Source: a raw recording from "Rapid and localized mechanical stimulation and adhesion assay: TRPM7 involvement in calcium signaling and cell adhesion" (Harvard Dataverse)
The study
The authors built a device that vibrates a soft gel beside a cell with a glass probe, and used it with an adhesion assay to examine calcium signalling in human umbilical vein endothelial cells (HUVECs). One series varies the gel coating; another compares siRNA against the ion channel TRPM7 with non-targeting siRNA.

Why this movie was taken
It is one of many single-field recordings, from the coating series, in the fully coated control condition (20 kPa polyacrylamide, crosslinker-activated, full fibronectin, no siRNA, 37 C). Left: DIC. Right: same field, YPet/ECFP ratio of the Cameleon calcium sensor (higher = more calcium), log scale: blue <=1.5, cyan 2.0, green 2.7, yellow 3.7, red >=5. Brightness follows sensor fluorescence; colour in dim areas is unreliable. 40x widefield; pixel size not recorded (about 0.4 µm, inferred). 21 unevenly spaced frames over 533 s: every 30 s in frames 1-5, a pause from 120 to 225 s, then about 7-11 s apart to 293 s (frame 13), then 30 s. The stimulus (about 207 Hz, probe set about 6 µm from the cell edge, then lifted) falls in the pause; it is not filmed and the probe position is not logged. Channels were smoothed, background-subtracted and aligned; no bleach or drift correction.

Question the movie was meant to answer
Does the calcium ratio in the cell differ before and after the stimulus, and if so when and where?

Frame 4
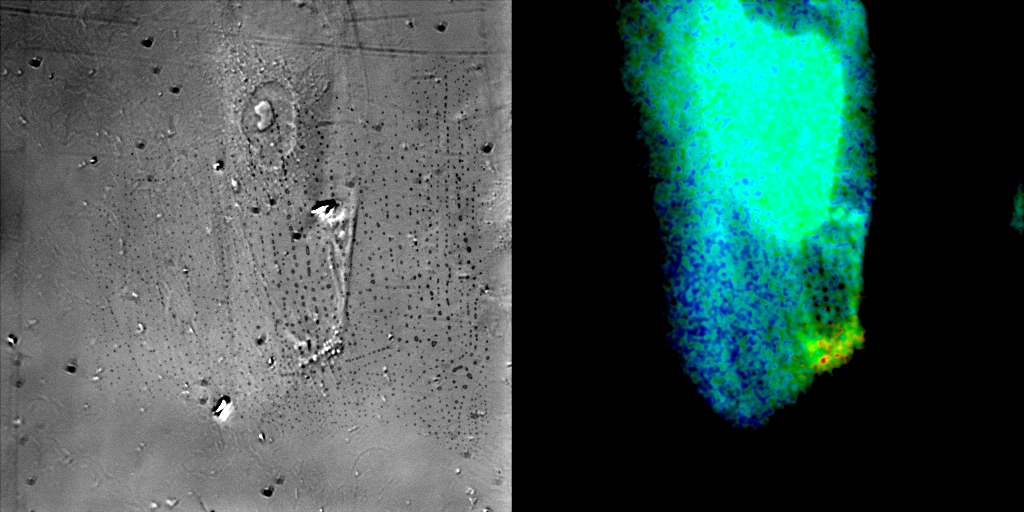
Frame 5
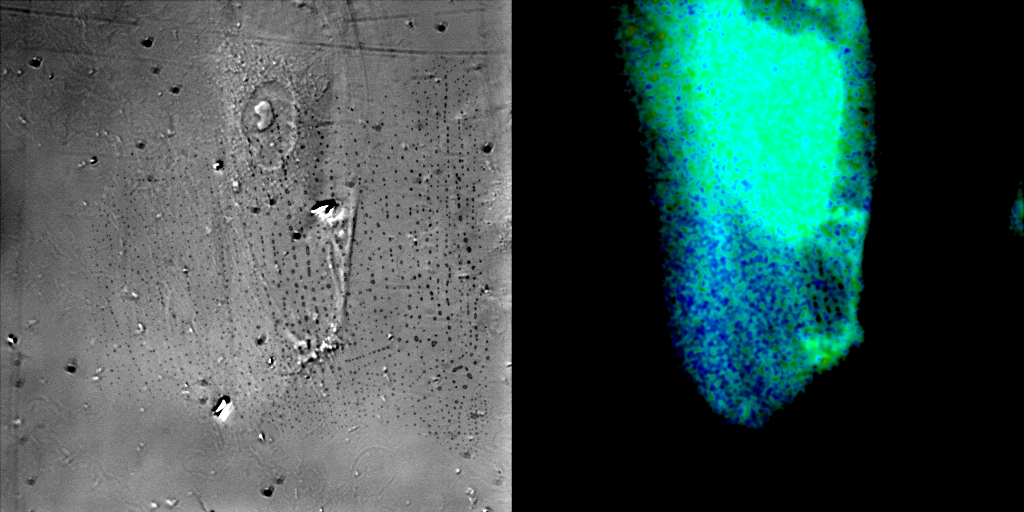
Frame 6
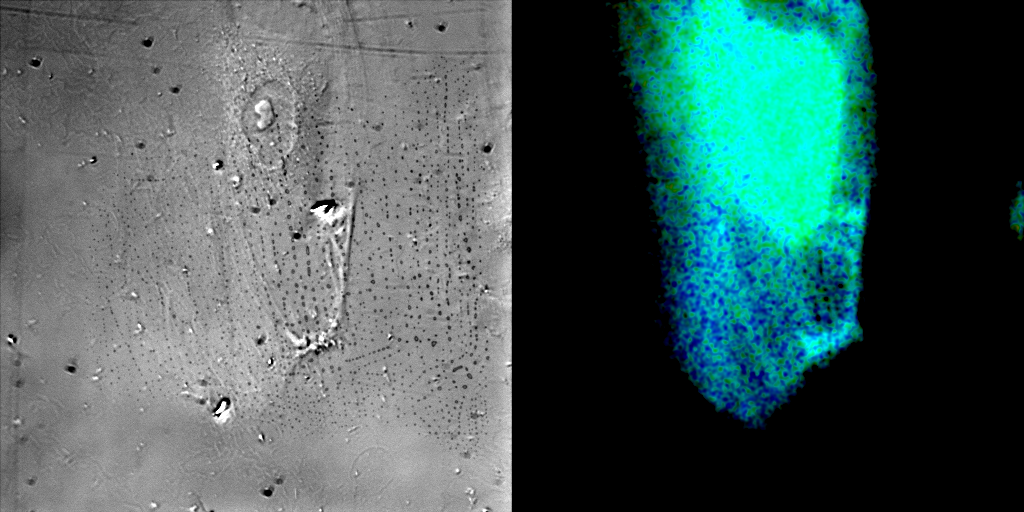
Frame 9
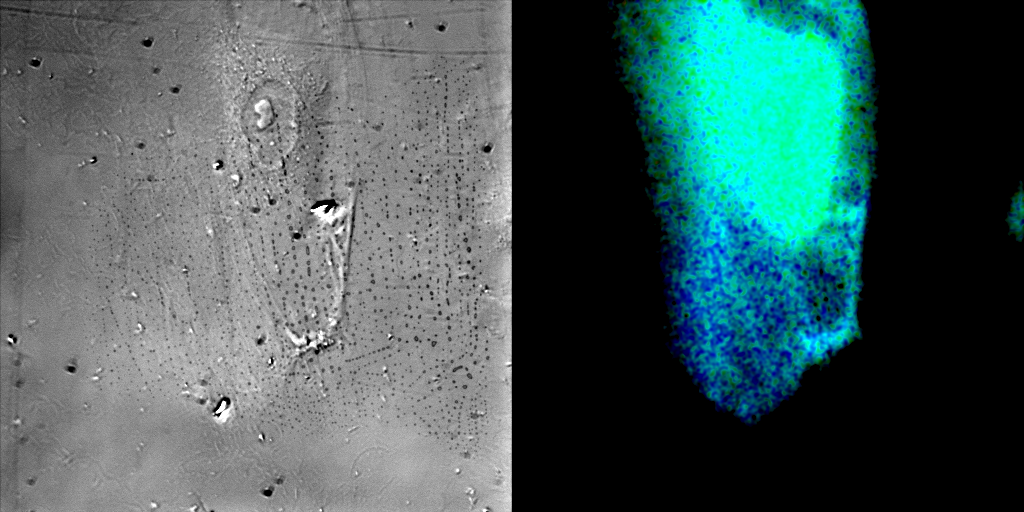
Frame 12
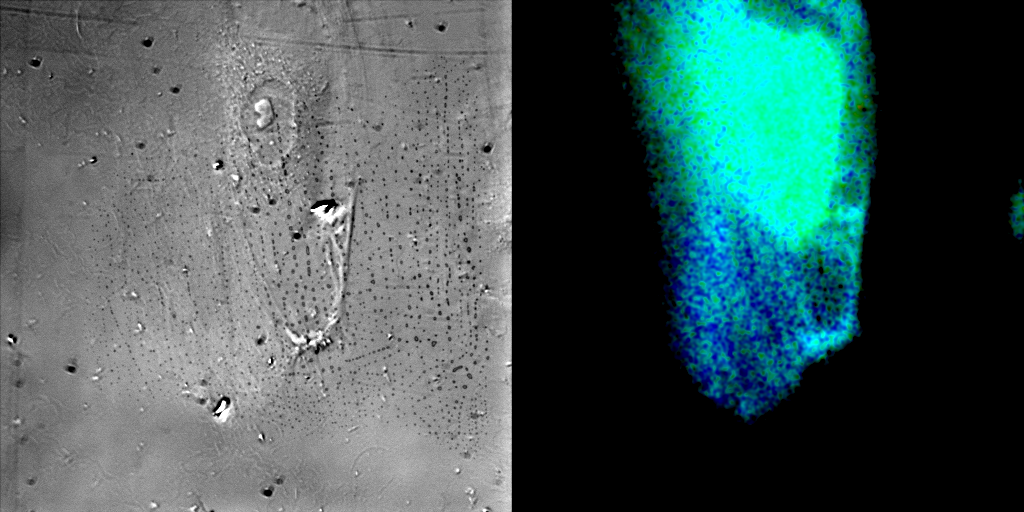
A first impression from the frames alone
Three calcium rises share one flank but occupy different parts of it, and the last largely spares the corner that hosted the second. Seen: in frame 2 the rise covers the whole flank including the corner. In frame 4 it is centred on the corner, with a remnant in frame 5. In frame 21 it runs along the flank between the refractile body and the corner, while the corner changes little. The opposite flank shows no comparable rise in any of these frames. Inference: the flank may hold several separately excitable sites (clusters of channels or ER release sites) rather than one fixed source, and the active site may shift as the corner stops retracting and load moves to the ridge. Frames are about 30 s apart here, so each may catch a different phase of a similar event: frame 4 could be the end of a flank-wide rise, and frame 21 the start of one.

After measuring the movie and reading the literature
Calcium rises differ along one cell edge
In one blood-vessel cell, three calcium rises appeared on the same edge outside the stimulus window; the second centred on a corner, while the last, caught only in the final frame, ran along the edge above it and hardly changed the corner, so whether the starting place really moved is unresolved.

The test that would settle this cannot be run: no onset was filmed. Frames around all three rises are 30 s apart and the last rise is in the final frame.

What is seen, in one cell: three rises on the right flank, at 30, 90 and 533 s, all outside the stimulus window, with no comparable change on the opposite edge. At 30 s ridge and corner rise together (log ratio +0.58 and +0.43). At 90 s the corner leads (+0.24 against +0.08), with a remnant at 120 s. At 533 s the ridge leads (+0.13; corner +0.04; quiet scatter about 0.01). The last rise also runs weakly up to the image top, and a corner region following the retracting tip rises slightly (+0.07), so the corner is largely, not wholly, spared.

Are the footprints really different? One of three pairs says so clearly. Frames 4 and 21 correlate at 0.03 along the flank, where shrinking frame 4 and adding real noise predicts at least 0.83; smoothing or capping the maps does not change this. Frames 2 and 21 agree moderately on the lower flank (0.65), and frames 2 and 4 (0.70) could share a corner source. As a control, four evoked responses in four other movies, sampled about every 5-10 s, kept a correlation of 0.75-0.98 in a matched edge band; none of the four fell as low as frames 4-21. Against me, those same events reshaped more than noise predicts, the peak wandered up to 52 px in one of them, and frames 4-5 of this cell correlate at only 0.69.

Raw-data handling: smoothing, decoding, misalignment, drift and clipping do not explain the last rise, although clipping hides the true peak of the first. The recording's end does matter: frame 21 may be the start of an ordinary flank-wide wave.

My reading: spontaneous local transients on one flank (about 0.9), with different lead sites in frames 4 and 21 slightly more likely than not (0.55). Separate excitable clusters and moving load are untested ideas.

In the five other movies opened, none shows a shifting footprint; two contain isolated edge rises, and one has a small late rise at the same place as its evoked response. The source paper measures a circle near the probe and noticed no flickers. Spontaneous peripheral calcium events near traction hotspots are known (PMC6685976), as are local pulses linked to retraction (PMC4421034). What remains new is one larger-area HUVEC example.

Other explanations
(a) f21 is the onset phase of a flank-wide event entering from the ridge or above the field, corner not yet reached. For: last frame, low amplitude, reaches the image top, and lower-flank agreement with f2 (0.65). Against: nothing measured; no onset was filmed. About 0.35-0.4. It would still give a non-corner start for f21, but not fixed separate sites.
(b) f2 and f4 share one corner source at different strength or phase. For: f4 falls with distance from the corner; f2 outer-edge clipping is greatest there; f2-f4 0.70 is only just below the lowest evoked pair, 0.75. Against: only 7.5% of the wider corner band is clipped; scaling predicts 0.99. About 0.5.
(c) f21 is a late decay of a missed event. For: 30 s gap; f4-f5 themselves correlate 0.69; peak moved 52 px in one evoked decay. Against: 0 of 4 evoked responses fell below 0.75. About 0.1.
(d) Misalignment, drift, focus, smoothing, clipping: checks. Below 0.03.
(e) Stimulus response: f2 and f4 precede it, f21 is at least 308 s after, f6-f20 quiet. Below 0.05.
(f) Membrane leak at the retracting corner (tip 504 to 489 px by 120 s, 477 by 533 s): possible for f4, not tested; f21 is away from it.

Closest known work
Nearest: PMC6685976 (opened, passages): Piezo1 calcium flickers without external force, enriched at the periphery and near traction hotspots; mobile channels proposed to serve changing hotspots. Same: spontaneous, local, peripheral. Differs: passages concern hNSPCs, flickers imaged by TIRF, traction measured. Left as new: only a larger-area, single HUVEC example with differing successive footprints, without a cause.
PMC3203865 (opened, passages): same laboratory and sensor, HUVEC; local versus global evoked responses.
PMC4421034 (opened, passages): review; local calcium pulses at the migrating front drive myosin retraction and adhesion. Differs: no comparison of successive footprints seen.
PMC10706333 (opened, passages): endothelial review; puffs occur spontaneously, pulsars repeat at fixed sites in native cells only.
PMC4422584 (opened, passages): source; cites flickers and TRPM7, reports none noticed.

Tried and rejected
Decay phase as the cause of the f21 footprint, in a matched edge band: 0 of 4 evoked events, 19 pairs, reached so low a correlation; correction: an earlier draft said five events. Display clipping: capping the maps does not restore f4-f21 agreement. Smoothing 3, 6, 10 px: f4-f21 stays 0.00-0.05. Channel misalignment: rejected. Calcium rises causing retraction steps: fluorescence tip moves 6.0 px after f2 and 3.9 after f4 against 2.3-2.6 otherwise, but DIC patch shifts show no step (0.9-1.3 px), so not claimed. Load shift to the ridge: no force read-out, untestable.

